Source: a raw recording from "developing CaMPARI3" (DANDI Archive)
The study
CaMPARI is a fluorescent calcium sensor that violet light converts permanently from green to red while calcium is high. Its fluorescence also dims reversibly when it binds calcium. To develop CaMPARI3, the authors expressed CaMPARI1 and candidate variants in mice with viral vectors and compared them by two-photon imaging of the living visual cortex.

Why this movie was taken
It is one of many recordings made for that comparison. A P60 mouse (AAV V15 D5) expresses CaMPARI3 variant 15 by local AAV injection; visual cortex, 140 µm deep by the recording's name, 950 nm excitation. It was recorded during visual stimulation, but stimulus type and times are not stored. Left: fluorescence; active neurons get darker. Right: the same area, fall below each pixel's 85th percentile in this clip, in noise units (1 black, 16 white), so a calcium rise would look bright. Each of 150 frames averages 12 raw frames (0.4 s); clip time 0 to 59.6 s, taken late in a longer recording. A 124-pixel crop is enlarged 3-fold and smoothed; no spatial scale. Crop and excerpt were chosen from the authors' traces, not at random. Faint flickering mottle is noise; uncorrected motion, bleaching, stray light or vessel shadows may also show.

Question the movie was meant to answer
Does this sensor variant's fluorescence change in the living cortex during visual stimulation, and if so where, when and for how long?

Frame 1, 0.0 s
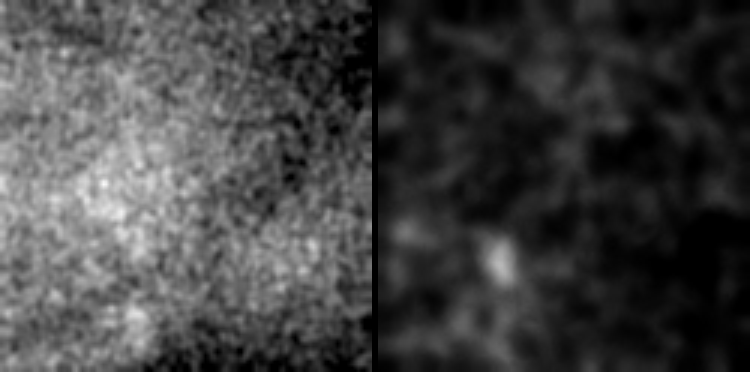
Neurons in the upper layers of mouse visual cortex (140 µm by the recording's name, probably layer 2/3) carry CaMPARI3 variant 15, delivered by local AAV injection. When such a neuron fires, calcium enters through voltage-gated channels. In the CaMPARI family, calcium-loaded calmodulin then binds its partner peptide and alters the chromophore's surroundings, so the green form dims; it brightens again as pumps and exchangers clear calcium. This reversible dimming is separate from violet-driven photoconversion, and the experiment asks whether it is large enough to follow visual activity in living tissue.

The sensor fills the tissue as a diffuse, uneven haze, probably mostly intermingled dendrites and axons, with few cell bodies clearly outlined. Darker areas at the margins hold little sensor or are shaded by vessels.

At the start, most of this tissue is already moderately dim, a median of about 4 noise units below its upper level. One compact, slightly elongated site within the well-labelled region is far dimmer, about 13 units at its core, with a weaker one some distance beside it. The main site may be a soma or thick dendrite with raised calcium, caught mid-event because the clip begins late in the recording. The shared part could be active neuropil, blood absorbing light, or a change in light. One frame cannot exclude motion or slow drift; recovery toward baseline would favour calcium.

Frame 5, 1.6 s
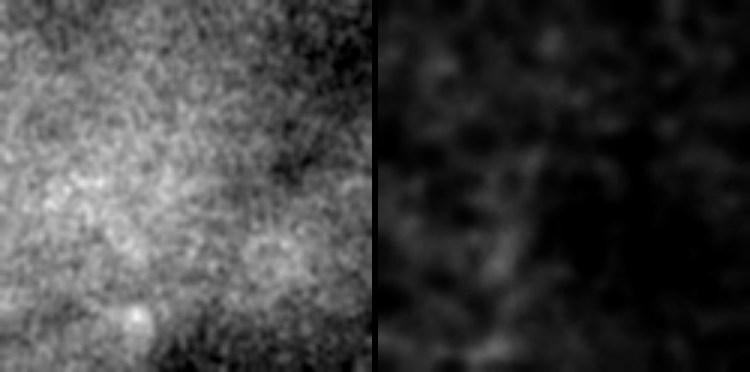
The main site is only starting to return toward its low-calcium state. Its peak deficit eases from frame to frame, but averaged over the site it holds almost level to 1.2 s and then drops by about a fifth at 1.6 s, when most of it still remains; the weaker site beside it follows a similar course. This is what I would expect if firing has just slowed or stopped, so that pumps and exchangers begin to outpace calcium entry and calmodulin lets go of its peptide. The observed change mixes calcium clearance with the sensor's own unbinding, so it does not time the firing.

The surrounding tissue takes the same step, holding level and then brightening at 1.6 s. Activity in the neuropil could subside together with the site, but lessening blood absorption or a change in light could do the same. Part of the site's recovery is therefore shared. The part peculiar to the site, its excess over the tissue around it, also shrinks, and that is the better evidence for local calcium. The residual deficit changes outline as it fades, mostly within the noise. No new strong response begins here.

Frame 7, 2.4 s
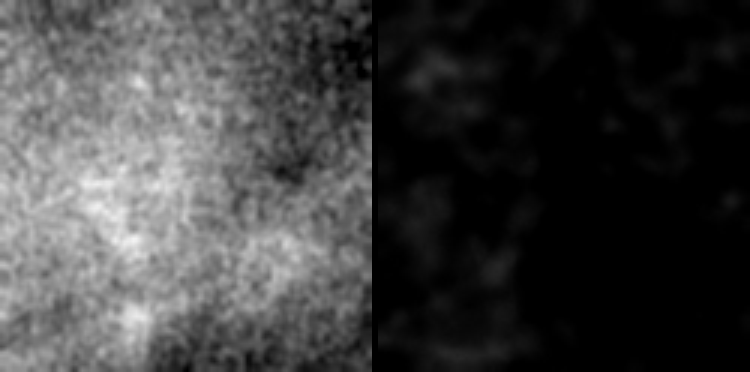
The tissue and the main site now recover quickly together. The site's deficit falls from about 7 noise units at 1.6 s to about 3 at 2.4 s, its fastest decline so far, and its excess over the surroundings halves. Most of the local sensor has probably released its calcium and brightened, but a residue remains, so this response is nearly rather than completely over.

The labelled tissue around it brightens in step, by about 4%, until more than half of the area sits at or above its upper level. Neuropil could do this if many dendrites and axons quieted together, for instance when a stimulus ends, but stimulus times are unknown. A brightening this widespread could also come from blood leaving the light path or from stray light. The shared change therefore says less about activity than the site's own larger recovery. The tissue's structures keep their places, so sideways movement is not an obvious cause. No cell starts a clear new response.

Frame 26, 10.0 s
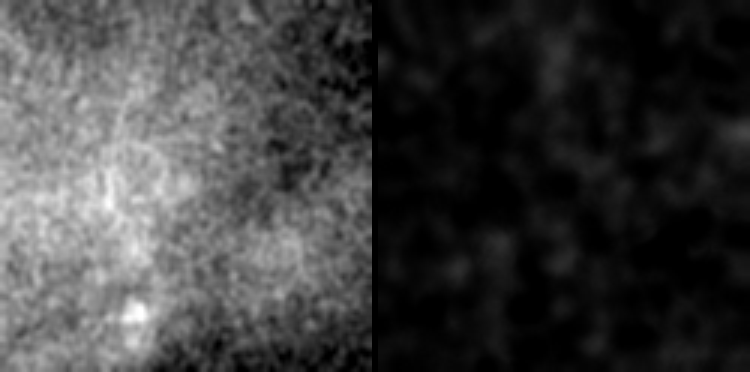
The tissue holds its low-calcium state for several seconds and then dims together. From 3.6 to 8.4 s almost none of it falls below its upper level, including the site that responded earlier, so I see no renewed firing there and the sensor is probably mostly calcium-free. The deficit appears at about 8.8 s and spreads across the field within roughly a second; by 10.0 s the whole area is about 6% dimmer than during the rest.

So abrupt and wide a change could be dendrites and axons taking up calcium together at the start of a visual response. Blood volume could contribute: in mouse visual cortex, even calcium-insensitive GFP dims when gratings appear (PMC12119086). Light could also change.

The site that responded earlier is beginning to dim slightly more than the tissue around it, and its bright patch is losing contrast. That is a possible onset of local calcium entry, but it is still small. A stronger, localised deficit that later recovers would favour calcium.

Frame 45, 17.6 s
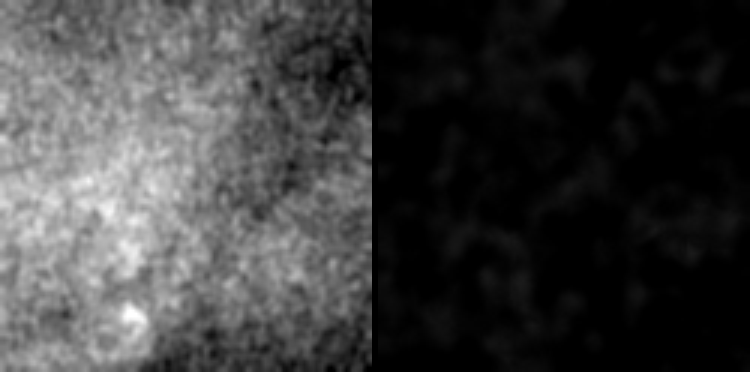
One compact site, probably a soma or thick dendrite, shows a local deficit best explained by raised calcium. It is the site that was dim at the start, in labelled tissue just above the bright structure near the lower margin. It falls clearly below its surroundings by 10.8 to 11.2 s, stays down through 13.6 s and has mostly recovered by 15.2 s. At its lowest it is about 14% below its own upper level, of which about two thirds is not shared with nearby tissue. Sustained firing, or a few bursts, would hold calcium-bound sensor dim for these few seconds.

The diffuse deficit thins out by 13.6 s while this site remains dim, so the site is not simply following a field-wide change. That is the localised, recovering signal that favours calcium.

The bright patch at the site fades and returns, as it would if the sensor there dims. The structures around it, including a hook-shaped process above and the bright structure below, keep their places and contrast, so movement is a weaker explanation, though a small depth shift is not excluded. The faint shared dimming near 16.8 s is too small and brief to count as a response.

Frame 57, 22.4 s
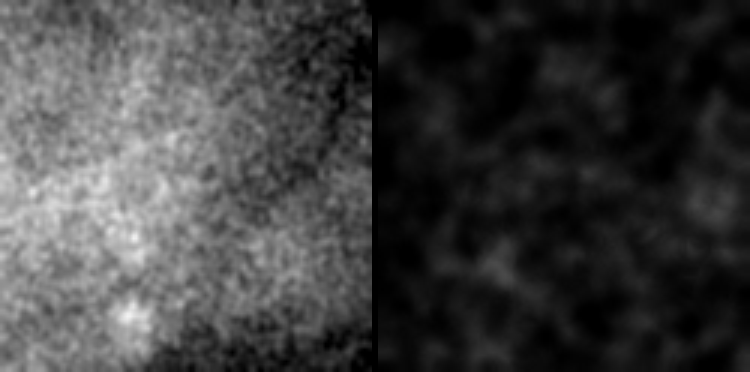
The tissue first returns to its low-calcium state, then dims again across most of the field. From 18.4 to 20.0 s almost nothing lies below its upper level, so most sensor is probably calcium-free. A deficit then appears at 20.8 s, slightly earlier in the sparsely labelled band, spreads across the field by 21.6 s and persists at 22.4 s, by which time the area is about 5% dimmer than at 18.8 s. It is deeper at the site that dipped near 11 s, just above the bright structure by the lower margin, and in a second patch toward the tissue's far side.

The onset comes about 12 s after the previous one and is as abrupt. Dendrites and axons taking up calcium together at the start of a visual response could dim the sensor this way, with the recurring site as a local contributor that is only beginning to separate. A stimulus-driven change in blood volume, or in light, could produce the shared part. Nothing moves sideways with it, and the hook-shaped process leading from the site stays visible, so tissue movement is not an obvious cause. A deeper, localised deficit would strengthen the calcium reading.

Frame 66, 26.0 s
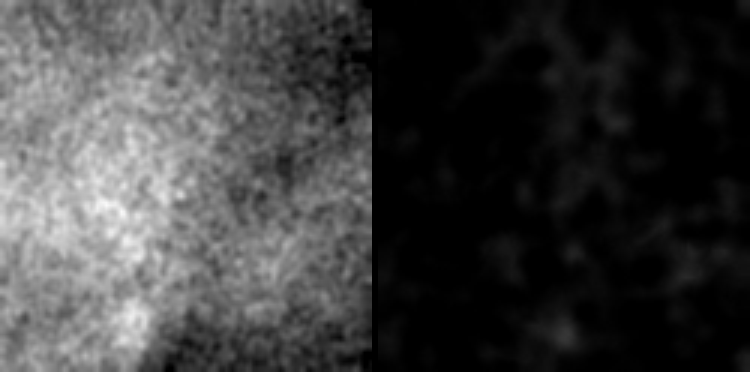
The small site just above the bright structure by the lower margin, probably a soma or thick dendrite, now gives the deeper, local signal that was missing at 22.4 s. Its deficit sharpens into a compact, elongated spot by 23.2 s, is largest near 23.6 s, holds through 24.0 s, weakens by 24.8 s and is small at 26.0 s. A burst of firing would do this: calcium-bound sensor dims for two or three seconds, then brightens as calcium is cleared.

The diffuse deficit persists to about 25.2 s and lifts by 26.0 s, perhaps as the neuropil quiets. The site dips well below its neighbours, by about 9% of its own brightness beyond what they share, so the field-wide change alone cannot explain it. The same site also dipped about 12 s earlier, again with diffuse dimming. Repeated visual drive could cause that.

Movement is a weaker rival here: the site's bright patch vanishes and returns while the hook-shaped process and the bright neighbour remain in place. The faint late deficit beside that neighbour is too slight to interpret.

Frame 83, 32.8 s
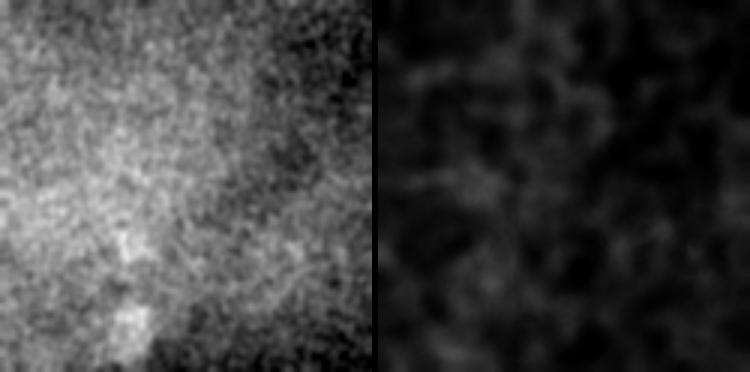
The tissue passes through a slight, brief dimming, rests, then begins a third strong shared one. The small site above the bright structure by the lower margin dips a little more than its surroundings at 27.2 to 27.6 s, too weakly to call a response, and then recovers: its bright patch condenses to a compact spot by 30.4 s, when almost nothing in the field lies below its upper level, so its sensor is probably largely calcium-free. The faint mottled deficit at 28.4 s also fades by 30.4 s.

Dimming resumes after about 31 s and by 32.8 s the whole area is about 5% dimmer than at 30.4 s, slightly deeper in a patch just above the recurring site, which is still visible but less bright. Similar dimming came near 9 and 21 s, so the spacing is close to 12 s. An earlier CaMPARI study in mouse visual cortex showed gratings for 4 s followed by 8 s of blank screen, which repeats every 12 s (PMC6202339); stimulus times are not stored here, but such a cycle could drive dendrites and axons together. Blood volume or light following the same cycle could contribute. The recurring site shows no distinct new dip yet.

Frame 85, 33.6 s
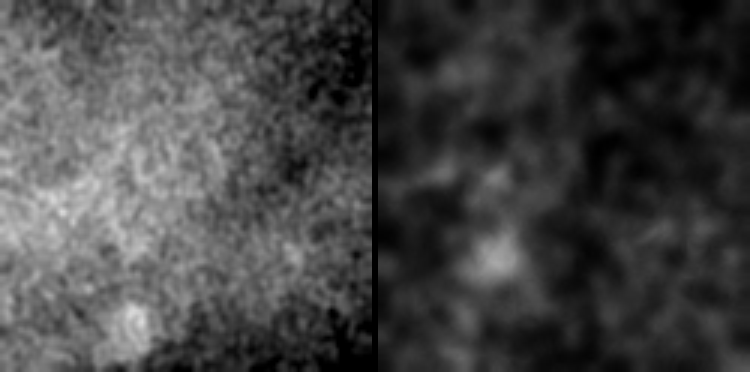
The small site just above the bright structure by the lower margin, probably a soma or thick dendrite, begins a third distinct dip, the one still missing at 32.8 s. Its deficit emerges as a broad patch at 33.2 s and becomes clearly deeper and more compact by 33.6 s, while its bright patch fades into the surrounding labelled tissue. Renewed firing could do this: calcium enters faster than it is cleared, and more of the local sensor shifts to its dim, calcium-bound form.

The diffuse dimming also deepens, with weaker local deficits above the site, perhaps from neuropil active at the same time. The site again dips after the wider tissue, about 11 to 12 s after its last dip, which strengthens the case for a repeating cause, possibly visual drive.

The neighbouring bright structure dims too, by about 9% since 30.4 s, close to the 8% lost by the field as a whole, whereas the site has lost about 16%. A general loss of light therefore cannot explain the whole local dip. The neighbour stays in place, so sideways movement is unlikely; a small depth change is not excluded. Recovery is not yet seen.

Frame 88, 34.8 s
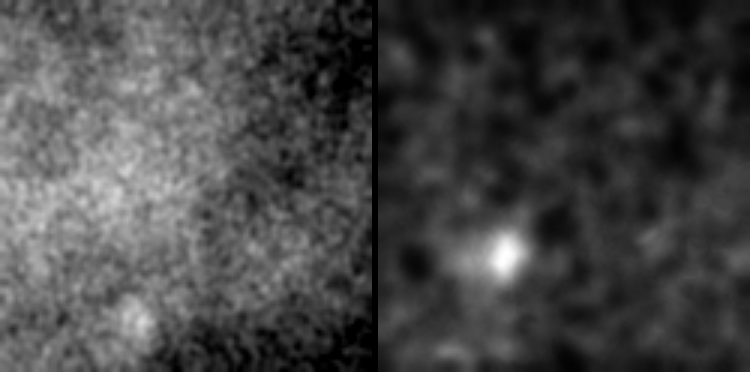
The small site above the bright structure by the lower margin, probably a soma or thick dendrite, carries its third dip to a plateau. Its deficit deepens quickly through 34.0 s and 34.4 s, then changes little by 34.8 s, as a compact core with a weaker shoulder on one side. Sustained firing could do this: calcium keeps entering until clearance balances it, or until most of the local sensor is already calcium-bound. The slope also includes the sensor's own binding speed, so it does not time the spikes.

The weaker deficits above the site fade somewhat, but the diffuse dimming does not: it reaches its deepest level so far, with the whole area about 8% dimmer than at 30.4 s. The site is therefore responding on top of a strong shared change. Its excess over nearby tissue grows from about 4 noise units at 33.6 s to nearly 8, and that local part is what favours a calcium rise.

Movement is not a good explanation. The tissue shifts too little sideways to matter, and the hook-shaped process and the neighbouring bright structure stay in place, somewhat fainter like the rest of the field. Recovery has not begun.

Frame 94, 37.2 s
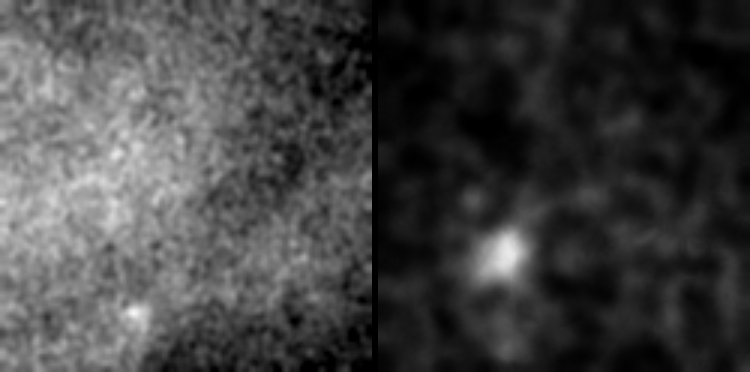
The small site above the bright structure by the lower margin, probably a soma or thick dendrite, stays dim on a plateau for about two more seconds. Its deficit is largest near 35.2 to 35.6 s and eases only slightly by 37.2 s. At its lowest the site is about 24% below its own upper level, the deepest dip so far, and its core has become no brighter than the tissue around it, which it normally outshines. Continued firing probably kept calcium high; sensor close to saturation could also flatten the signal. At about 4 s near full depth, this dip outlasts the one near 23 s.

The surrounding deficit begins to ease at 37.2 s but is still clear, having lost about a quarter of its depth. The site's excess over those surroundings hardly changes from 34.8 to 37.2 s, so the slight easing at the site is mostly the shared brightening, and its own recovery has scarcely started. Weak shapes elsewhere in the field are not distinct from noise.

The core stays in place, and so does the neighbouring structure, which favours calcium over movement. The oblique shoulder beside the core varies, and noise is enough to explain that.

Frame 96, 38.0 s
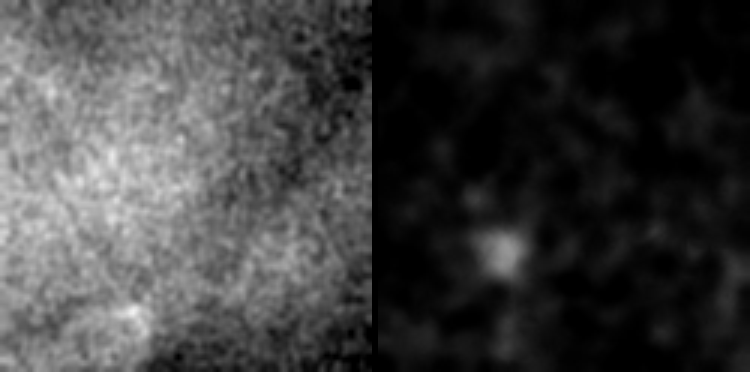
The small site above the bright structure by the lower margin, probably a soma or thick dendrite, now begins a clear recovery. Its deficit falls by about a quarter between 37.2 and 38.0 s, in two steps, and the core stays in place. Firing has probably slowed or stopped, so pumps and exchangers outpace calcium entry, and sensor that has released calcium brightens again. The site is still well below its upper level nearly 5 s after this dip began.

The deficit in the surrounding tissue falls by about 40% over the same two steps, although it does not vanish. That shared brightening, close to 3%, could be neuropil quieting, a return of blood volume, or a change in light; the site brightens by nearly 6%, so about half of its recovery may be shared. Its excess over the surroundings shrinks by only about 15%, which means that calcium, or calcium-bound sensor, at the site itself is lingering while the wider tissue settles.

The neighbouring bright structure and the process near the site keep their outlines apart from noise, so I see no need to invoke a depth shift.

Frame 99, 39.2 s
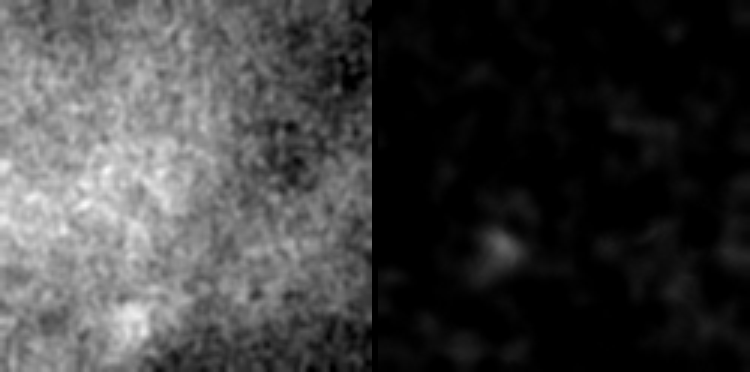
The small site above the bright structure by the lower margin, probably a soma or thick dendrite, keeps recovering, but each step is smaller than the last. Its deficit falls clearly to 38.4 s and again to 38.8 s, then barely changes by 39.2 s, when roughly two thirds of the 38.0 s value remains. A slowing return is what I would expect once firing has stopped and calcium extrusion weakens as calcium approaches rest, with slow release of calcium by the sensor probably adding to the tail. Low-rate firing could also hold up the remainder. The site has now been below its upper level for about 6 s, its longest dip so far.

The surrounding tissue is already near its low-calcium level, so the residue is mostly local: the site still lies about 5 noise units below its neighbours, as deep as the whole local part of its dip near 23 s. The residue's outline becomes oblique, but it stays centred on the same place, and neighbouring structures do not move with it. Movement is therefore an unlikely reason for the persistence.

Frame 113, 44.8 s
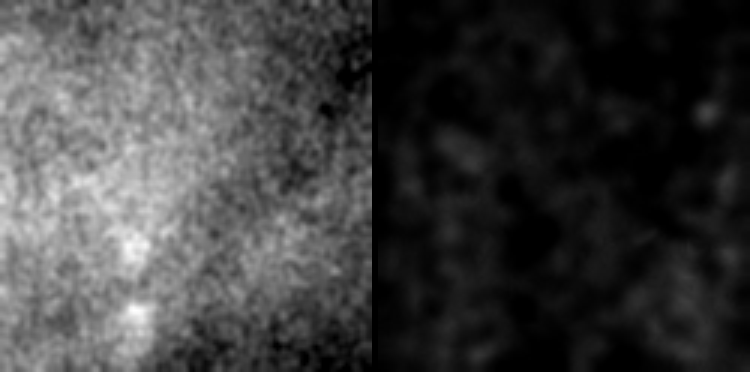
The small site above the bright structure by the lower margin, probably a soma or thick dendrite, completes its recovery slowly. Its deficit lingers as an oblique patch at 40.0 s, is weak but still slightly greater than in its surroundings at 41.2 s, and merges with them only by about 42.8 s. The whole dip therefore lasted about 9 to 10 s. Calcium there has probably returned near rest and the sensor has released it. The site's bright patch then re-forms, joined to the hook-shaped process at 42.8 s and compact from 44.0 s.

The wider tissue dims slightly from 39.6 to 42.8 s, clears at 44.0 s and starts to dim again by 44.8 s. The slight first dimming falls between the larger events, so not every shared change follows the roughly 12 s rhythm; neuropil activity, blood volume or light could each cause it. The renewed dimming at 44.8 s comes about 12 s after the one near 32.8 s and fits the rhythm. Weak patches at 42.0 and 44.8 s shift position and are not convincing responses. At 44.8 s the site stays bright while its surroundings dim, so no fourth dip has started.

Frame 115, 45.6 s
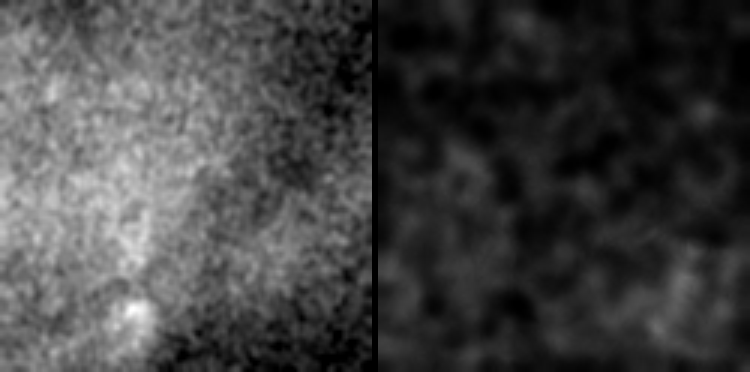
The tissue enters another shared dimming. Its diffuse deficit deepens in two steps and by 45.6 s covers most of the field, strongest along the edge of the labelled patch toward the far lower margin. Dendrites and axons taking up calcium together could do this. The onset comes about 12 s after the dimming near 32.8 s, so the spacing seen near 9, 21 and 33 s continues. The area as a whole has lost about 5% of its brightness since 44.0 s, within roughly one and a half seconds, which suits a common drive; blood volume or light tied to the same cycle remains possible.

The deepest part is broad and ill-defined. It lies beside a faint ring in that labelled patch, perhaps a soma with a sensor-poor nucleus, but it also runs along a labelling border, so neuropil, shading or movement could each shape it.

The small recurring site loses its compact bright patch and its lead over the surrounding tissue starts to shrink, yet its deficit is hardly greater than theirs. In earlier cycles the site separated from the wider dimming within a second or two, but a distinct fourth dip is not yet established.

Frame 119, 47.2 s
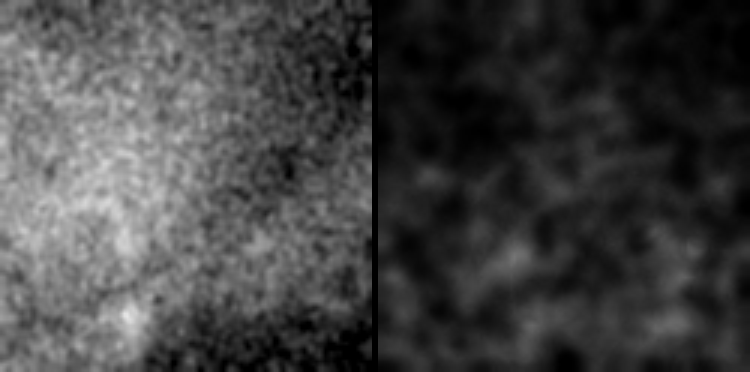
The small recurring site above the bright structure by the lower margin, probably a soma or thick dendrite, begins a fourth dip. A faint local deficit separates from the diffuse dimming at 46.0 to 46.4 s, becomes compact by 46.8 s and extends into a lower oblique tail by 47.2 s. Renewed firing could be raising calcium there and moving more sensor into its dim form, but this onset is slower and shallower than the one near 33 s, so fewer spikes or a weaker drive are plausible. It follows the wider dimming by about a second, as before, and comes about 12 s after the last onset, so the rhythm holds.

The wider tissue stays dim throughout, and the far lower patch remains deeper than most of it, so the site stands out by only about 3 noise units at 47.2 s. Movement is not obviously involved: the hook-shaped process beside the site and the ring in the far labelled patch are lasting features of this tissue, and the field does not shift as the dip develops. Further local deepening, then recovery, would favour calcium.

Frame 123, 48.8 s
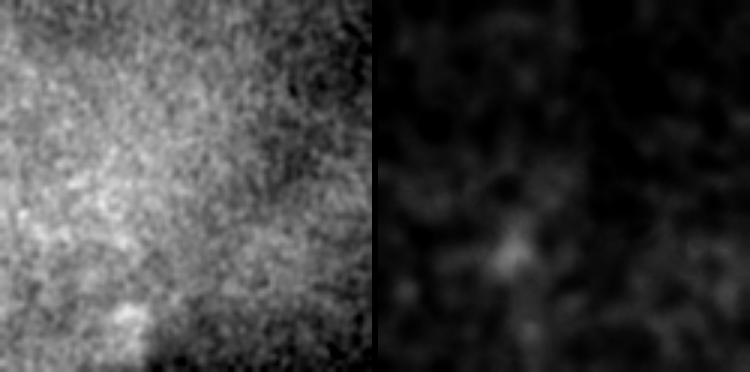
The small recurring site, probably a soma or thick dendrite, holds its fourth dip while the tissue around it recovers. Its own deficit grows only slightly, to a maximum near 48.4 s, and is unchanged at 48.8 s as a narrower, more upright core. The diffuse deficit fades over the same period, most clearly beyond the site in the sparsely labelled band. The site's excess over its neighbours therefore rises from about 3 to nearly 5 noise units. This separation favours a local calcium rise: continued spikes could keep entry at or just above clearance here while neuropil perhaps quiets. The dip remains clearly shallower than the third, so weaker firing is plausible.

The separation I asked for at 47.2 s has therefore appeared, though more because the surroundings brighten than because the site darkens further; recovery has not. The core's changing outline is within the noise, and the bright neighbour and hook-shaped process stay in place, so I see no sign that movement produces the dip.

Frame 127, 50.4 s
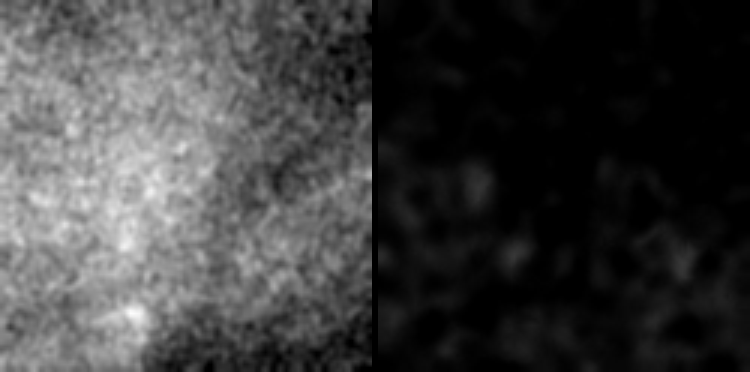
The small recurring site, probably a soma or thick dendrite, now shows the recovery that was missing at 48.8 s. Its deficit eases at 49.2 s, stretching briefly upward, then shrinks step by step until about half remains at 50.4 s. Firing has probably slowed or stopped, so calcium is being cleared and the sensor is releasing it and brightening. At about 5 s so far, this fourth dip is both shallower and shorter than the third, as fewer spikes would produce.

The surrounding deficit also lifts, almost completely in the upper tissue by 50.4 s, so part of the recovery is shared. The excess peculiar to the site falls as well, from more than 4 to under 3 noise units, which favours clearance of local calcium. A weak patch just above the site emerges at 49.6 s and outlasts that clearing, but it is too faint to call a second responding cell.

The bright patch beside the core re-forms as the deficit shrinks, as a recovering sensor would produce. No sideways shift accompanies it.

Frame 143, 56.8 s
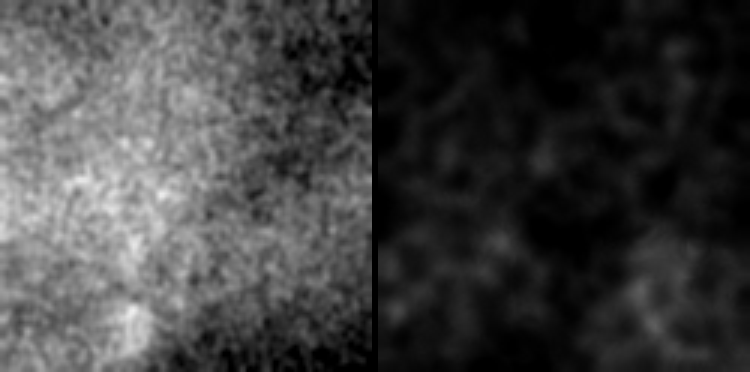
The tissue completes its recovery, rests for several seconds, then begins a fifth shared dimming. The recurring site loses almost all of its last deficit by 51.6 s, so its calcium has probably returned near rest and the sensor has released it. From 53.6 to 55.6 s almost none of the labelled tissue lies below its upper level, and the site's bright patch condenses to a compact spot, as it did between earlier dips.

The field starts to dim at about 56.0 s, and by 56.8 s a deficit covers most of it, about 12 s after the last such onset. Five dimmings near 9, 21, 33, 45 and 57 s make a repeating cause more likely, with neuropil answering a regular visual stimulus the natural candidate, though blood volume or light following that stimulus could contribute. The site's patch fades too, and its deficit already exceeds that of nearby tissue by about 2 noise units, so a new dip is probably starting there, with little or no delay this time.

A deeper deficit lies in the far lower tissue, where weak, shape-changing traces lingered into the quiet period. Its broad, ill-defined outline gives no sign of one active cell.

